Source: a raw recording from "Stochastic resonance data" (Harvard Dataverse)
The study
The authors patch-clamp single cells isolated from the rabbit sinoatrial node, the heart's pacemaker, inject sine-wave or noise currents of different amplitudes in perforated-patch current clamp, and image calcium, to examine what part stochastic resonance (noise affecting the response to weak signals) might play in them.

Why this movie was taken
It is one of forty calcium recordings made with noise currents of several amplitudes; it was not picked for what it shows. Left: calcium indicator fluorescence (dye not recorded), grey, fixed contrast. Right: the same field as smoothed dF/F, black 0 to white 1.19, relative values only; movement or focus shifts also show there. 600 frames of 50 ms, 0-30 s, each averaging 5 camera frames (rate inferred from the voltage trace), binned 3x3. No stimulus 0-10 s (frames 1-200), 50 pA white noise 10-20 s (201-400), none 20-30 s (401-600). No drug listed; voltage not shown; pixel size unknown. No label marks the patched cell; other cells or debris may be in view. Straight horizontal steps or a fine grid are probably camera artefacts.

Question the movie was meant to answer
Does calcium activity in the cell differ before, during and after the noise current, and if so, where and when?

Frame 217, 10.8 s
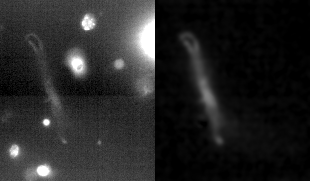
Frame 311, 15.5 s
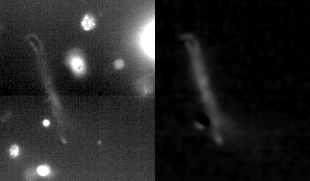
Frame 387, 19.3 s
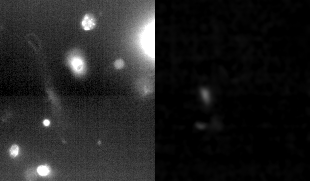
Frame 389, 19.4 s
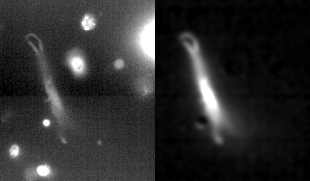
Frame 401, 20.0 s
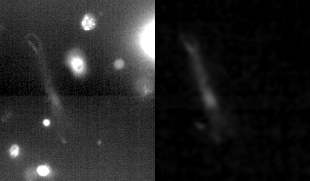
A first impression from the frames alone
Beat interval drifts smoothly under random input: shorter, longer, then short before failure. Seen in the kymograph, read by eye: intervals start near 0.6 s, shorten to roughly 0.45-0.5 s around 13.5-15 s, return to about 0.6 s for 16-19 s, then shorten to about 0.45-0.5 s for the last weak beat. Neighbouring intervals resemble each other, whereas independent noise triggering of each beat would scatter them. Inference: a slow internal variable (store load, cytosolic calcium or sodium, or phosphorylation) may set the period while noise only permits firing. Slow components in this particular noise trace could do the same. Only about 300 frames are distinct, so timing is coarse.

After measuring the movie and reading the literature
Noise-woken pacemaker cell's beat interval drifts; cause unresolved
In one silent heart pacemaker cell woken by random current, the gaps between calcium beats shortened and lengthened gradually instead of jumping about, which four other noise recordings did not clearly show, and whether the cell or the injected current caused it is untested.

The decisive test, whether the intervals follow the injected current, could not be run: the voltage and current traces were not available. What follows concerns one cell, one run and 17 intervals.

A silent rabbit pacemaker cell begins to beat about half a second after noise current is switched on. The first reader saw its beat interval drift smoothly. Sub-frame timing of 18 calcium upstrokes confirms this: 0.65 s, shortening to 0.45 s near 14 s, about 0.6 s from 16 to 19 s, then 0.47 s. Neighbouring intervals correlate (0.49, permutation p=0.005), and no single interval is responsible. Coarse sampling would make neighbours anticorrelated, and four segments of the cell agree. The pattern was chosen by eye, so these p values flatter it. 'Failure' is really a fade, with two weaker beats after the noise stops.

The drift does not repeat: 0 of 4 other testable cells show it during noise. One of two regular cells shows similar correlation before noise; the second does only if a long interval is dropped.

What could cause it? Simulated oscillators, or a simple integrator, driven by memoryless noise reach this correlation in under 1% of runs. So being an oscillator is not enough, and a slow influence is needed unless this is chance. It might lie in the cell, the patch or the particular noise trace. Nothing identifies an internal variable: beat size does not predict interval, and the link to diastolic calcium is expected, since short intervals leave less time for decay.

The current remains a strong rival because the noise seems to have been reused. In recordings 578, 591 and 609, large beats coincide within about 20 ms at 12.30, 14.00, 15.55 and 18.62 s, and upstrokes correlate at zero lag during noise but not before. One shared waveform is my inference. Recording 577 shows a few coincident beats but no significant locking: 0 of 5 pairs, and p=0.09 for its best stretch after scanning. That does not clear the current, since the two fast cells lock only weakly (p=0.07).

In the parts I could read, the source paper reports waking by noise and post-stimulus memory, possibly through store load or phosphorylation, but not interval correlation. The nearest paper, PMC4062511, finds no interval correlation in steadily beating guinea pig cells and cites the same for rabbit. What is left as new is a single woken cell that departs from this. The observation stands; the first reader's slow internal variable is neither supported nor excluded.

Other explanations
1. The particular injected waveform wrote the interval sequence (about 35%). FOR: the recordings seem to share one noise waveform. Calcium upstrokes of 578 correlate near zero lag with 591 (0.70), 609 (0.49), 610 (0.33) and 597 (0.26) in noise; none of these pairs is significant before noise. Six of 10 pairs among these five pass p<=0.005; 610-591, 610-597 and 591-597 do not (p 0.06-0.10), and 609-610 and 609-591, 609-597 do. 578 and 591 share 4 of 5 beats within 30 ms, 578 and 609 6 of 7. In 577, beats at 10.56, 12.29, 12.82 and 19.83 s fall near events in these cells. AGAINST: 577 shows no significant locking: 0 of 5 pairwise cross-correlations (-0.04 to 0.18, p 0.09-0.57), whole train p=0.10, best six-beat stretch p=0.09 after scanning all stretches. The early-window p=0.014 in a check does not survive that scan. This absence is weak evidence: fast cells 610 and 597 also reach only p=0.07. It is not established that 577 received the shared waveform, and white noise that is truly flat rarely gives such drift. The -0.68 correlation of intervals with 610 fits no simple common drive.

2. Chance in a process with independent intervals (about 18%). FOR: post hoc choice, 0 of 4 repeats in noise. AGAINST: p 0.005-0.015, robust to leaving out any interval.

3. Frame duplication, averaging or movement (about 2%): simulation gives the wrong sign, and four segments agree.

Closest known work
PMC4062511 (opened, passages), nearest: guinea pig pacemaker cells at steady state show no significant autocorrelation of cycle length over lags 1-20, and it cites Wilders and Jongsma for the same in rabbit. Same measure, opposite result; no noise, long steady runs. What is left as new is one woken cell in a 10 s noise run with correlated intervals.

PMC3695077 (opened, passages): rabbit cell cycle length follows the local-calcium-release period of that cycle; no noise or multi-beat drift.

PMC4014400 (opened, passages): neurons under dense current noise remain phase oscillators with predictable spike times; neurons, not interval drift.

PMC13174630 (source, opened, passages): post-stimulus memory, not interval correlation.

PMC5834212 (not opened, abstract): frozen noise injected in thalamic cells; relevant to rival 1.

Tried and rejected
Sampling and frame duplication: simulated, gives negative correlation. Regional artefact: four segments agree. Simple trend: quadratic R2 0.04. Store-load proxy: amplitude does not predict interval. Common rate drive: r 0.10 (597), 0.09 (609), -0.68 (610). Locking of 577 to other recordings: not significant by any corrected test, while the method detects 578-591 and 578-609. Dropped from my first draft: 'early beats are locked, the middle free-runs' (window-scan p=0.09) and 'an oscillator explains the drift' (simulated oscillators in memoryless noise give independent intervals, mean correlation -0.06). Not run: any test on the injected current or voltage.

